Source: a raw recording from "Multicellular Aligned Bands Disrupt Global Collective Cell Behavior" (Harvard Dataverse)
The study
The authors confine primary pig aortic valve interstitial cells to microcontact-printed circular collagen islands, nominally 400 µm across, on polyacrylamide gels of about 20 kPa, and study their collective behaviour. The files are unlabelled; cell type is inferred from the paper.

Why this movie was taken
It is one of many untreated islands photographed about daily on culture days 1-4, in standard medium (DMEM, 10% FBS). Single panel, 10x phase contrast, grey only, about 1 µm per pixel (inferred). Four frames: day 1 (0 h, about 24 h after seeding), day 2 (27.4 h), day 3 (50.8 h) and day 4 (80.1 h). Per the paper, medium was changed every 48 h and a caspase dye, not shown here, was added before imaging. Islands N-1 and N-2 are crops of one camera field. Single cells cannot be followed between frames. The island was relocated and cropped at each visit, so focus, contrast and position vary; the black margin is outside the camera field. Each frame was divided by its smoothed background, then shown at one fixed contrast.

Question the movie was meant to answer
How, if at all, do the number, shape and arrangement of cells on a circular island change over four days in culture?

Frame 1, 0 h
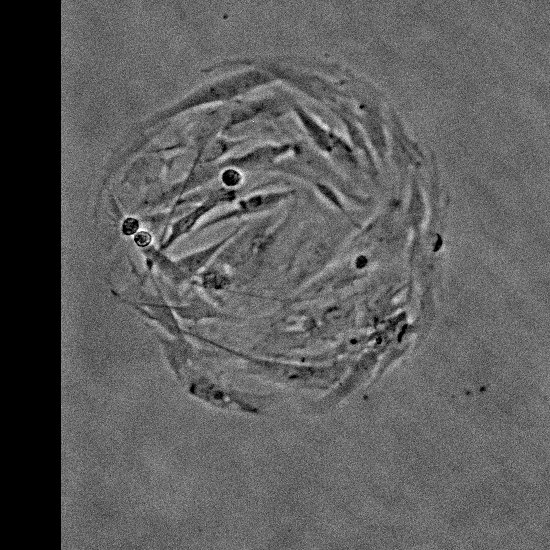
Valvular interstitial cells are the fibroblast-like cells that maintain the collagen-rich matrix of the aortic valve leaflet. They grip collagen through integrins and pull on it with actomyosin. In other cultures, stiff substrates and serum push them toward a contractile myofibroblast state, and some of these cells die or calcify. Here the printed collagen gives them a disc to hold, while the bare polyacrylamide around it offers almost no adhesion. Cells at the rim can therefore pull only inward or along the edge, and tension passes between neighbours and through the gel. The daily visits ask whether division, loss and crowding change the number, shape and arrangement of cells within this fixed boundary.

About a day after seeding, the cells have already attached, spread and filled most of the disc, leaving the surrounding gel essentially empty. Spindle-shaped cells bend along much of the rim, as expected when an edge guides spreading. Inside, cells lie in several directions, some overlapping, and the centre looks covered by very thin, flat cells whose borders phase contrast barely resolves. Three rounded cells with bright halos sit on the layer, two of them touching at the rim; they could be dividing, poorly attached or dying, and one frame cannot decide. Dark granules are probably debris or cell fragments.

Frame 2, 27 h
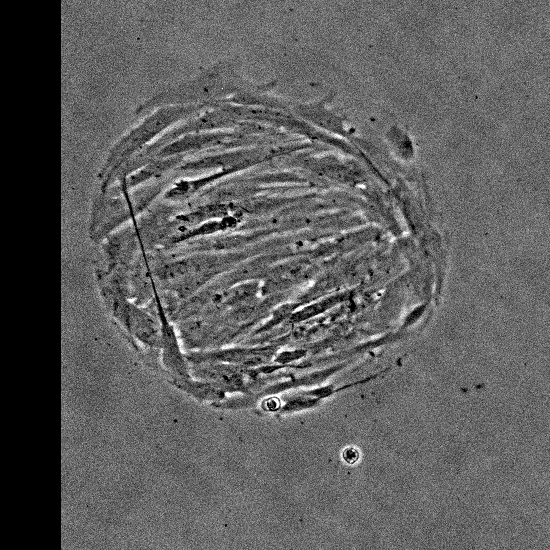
Over this day the valvular interstitial cells have organised from a patchwork of directions into a largely shared alignment. Long, narrow cells now run nearly parallel across most of the disc, including the centre where only very flat cells were discernible before. Elongated cells that crowd together tend to line up with their neighbours, and actomyosin tension probably reinforces that axis. Division may have added cells, but sharper contrast in this visit could exaggerate the filling, so I would not infer a count.

The edge still imposes its own direction: cells curve along the upper and lower rim, while at the two sides the cross-island array meets rim cells at an angle. Near one side, a cell extends a straight process across the array, suggesting tension. The earlier rounded cells are no longer recognisable; one rounded cell now sits at the lower rim and another on bare gel, perhaps detached. Their fate is unknown.

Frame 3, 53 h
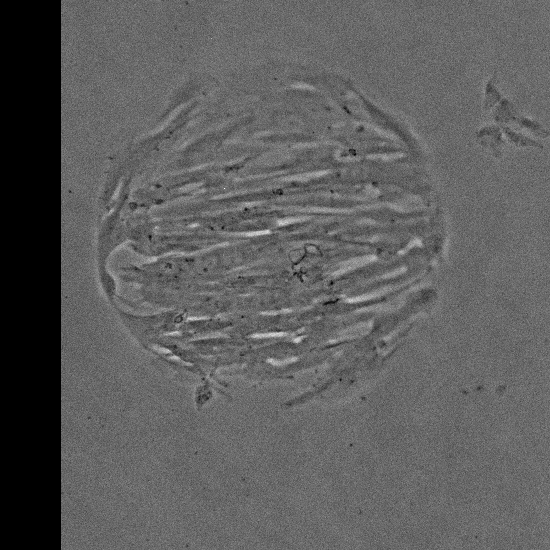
The valvular interstitial cells have kept the alignment they built the day before. Long, parallel cells still span the disc on nearly the same axis, while cells along the rim follow its curve. An axis that lasts a day probably sustains itself: packed neighbours hold each other in line, tension along them favours stress fibres in that direction, and matrix they deposit could add guidance. None of these is visible here.

The rim and interior still disagree at the sides. At one, a rounded, smooth-bordered patch separates the ends of the cross-island cells from the rim cells, either a very flat cell or a small opening under tension. The straight process across the array is gone, so that arrangement was temporary.

Both rounded cells are also gone, fate unknown. One granular cell now projects beyond the rim, and a small spread group sits off the island, perhaps on stray collagen. Contrast is lower, so fewer dark cell bodies do not show cell loss.

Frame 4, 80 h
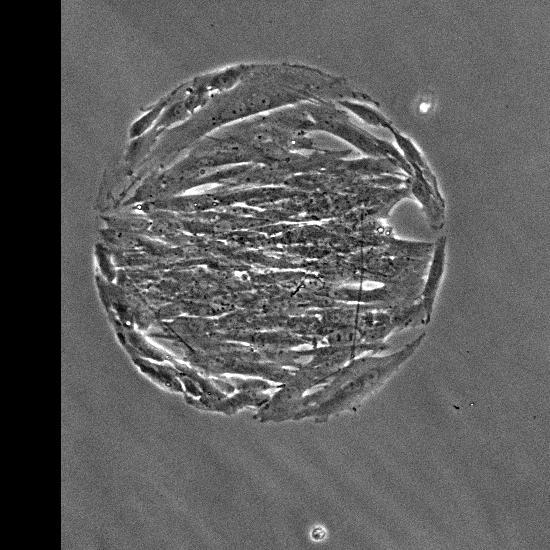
The valvular interstitial cells stay as ordered on day 4 as on day 3: narrow, tightly packed cells still run across the disc, while rim cells follow the edge. Their shared axis is not frozen, having turned by roughly 10-15 degrees since day 2 relative to marks on the gel, so neighbours probably keep readjusting together. Division is probably adding cells. Low in the array, an oval cell holds two short, dark parallel bars about 12 µm apart, set across its long axis and resembling separating chromosomes in anaphase, so its daughters would part along the alignment. Better contrast still prevents a fair count.

The layer is not sealed. Where cross-island cells meet the rim, a smooth, concave opening as pale as bare gel now lies on the side opposite the earlier patch, whose site is now covered by cells. Its arched border suggests cells pulling around a place where attachment failed or a cell was lost, though uneven coverage could also leave it.

The projecting cell and off-island group are gone. Two bright bodies lie off the island, one rounded like a detached cell and one too blurred to identify, probably floating. A long, straight line crosses many cells with no cell body visible on it, so it may be a fibre, a gel crease or a very thin process.

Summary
Valvular interstitial cells hold printed collagen through integrins and, as known from other work, pull on it with actomyosin. The poorly adhesive gel confines them, so the rim guides edge cells while interior cells align with each other.

At 0 h, about a day after seeding, spread cells already covered most of the disc. Many followed the rim, but the interior was a patchwork of directions with very flat cells at the centre. By 27 h, long, narrow cells shared one axis across the disc, close to a weak average tilt already present at 0 h, so the cells may have amplified an early bias. The order persisted at 53 h and 80 h while the axis turned slowly, by roughly 10-15 degrees in all. Rim cells still followed the edge, so the two directions conflicted at the sides. Crowding, tension and deposited matrix probably maintain the alignment, but none was measured.

By 80 h the interior looked tightly packed, with one likely dividing cell and a smooth opening at one side. A few rounded cells appeared and disappeared between visits, with unknown fates.

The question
The movie answers partly. Arrangement is the clearest part: mixed interior directions at 0 h become a shared axis by 27 h. On a scale from 0 (no common direction) to 1 (all parallel), interior order is about 0.3, 0.55, 0.65 and 0.6 at the four visits; lower contrast alone would not produce the low first value. Shape is answered moderately well: interior cells look longer and narrower from 27 h, although changing focus and contrast affect how well borders show. Number is not answered. The packed layer and likely division at 80 h fit an increase, but overlapping borders, low contrast at 53 h and a missing nuclear label prevent a count, and losses cannot be tallied. Three other untreated islands suggest that a shared axis is common but its course varies: two aligned progressively up to 53 h, while one was already aligned at 0 h and looked disrupted by 80 h.

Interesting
1. The pale patch at 53 h and opening at 80 h lie at opposite ends of the shared axis, where it meets the rim. Spindle-shaped cells in a disc are known to form two alignment defects (PMC8767198), and detachment might favour such places. Low confidence: the first site may be a flat cell, and the other islands disagree, one opening near an axis end and another at the flank of its array. Test by mapping orientation and openings over many islands, with traction microscopy and time-lapse.

2. The likely anaphase cell at 80 h would divide along the shared axis. Proliferating cells can orient the spindle along their interphase long axis (PMC7521479), so division could reinforce alignment. Moderate confidence in mitosis, low in any rule from one cell. Test with a live DNA label, comparing division angles with and without low-dose myosin inhibition.

3. At 80 h, bright clefts separate parts of the rim from the interior array. Rim and interior cells may be two weakly coupled mechanical groups. Low confidence, since sharper contrast could reveal older clefts. Test by staining N-cadherin, F-actin and alpha-smooth muscle actin, then cutting at the boundary by laser and measuring recoil.

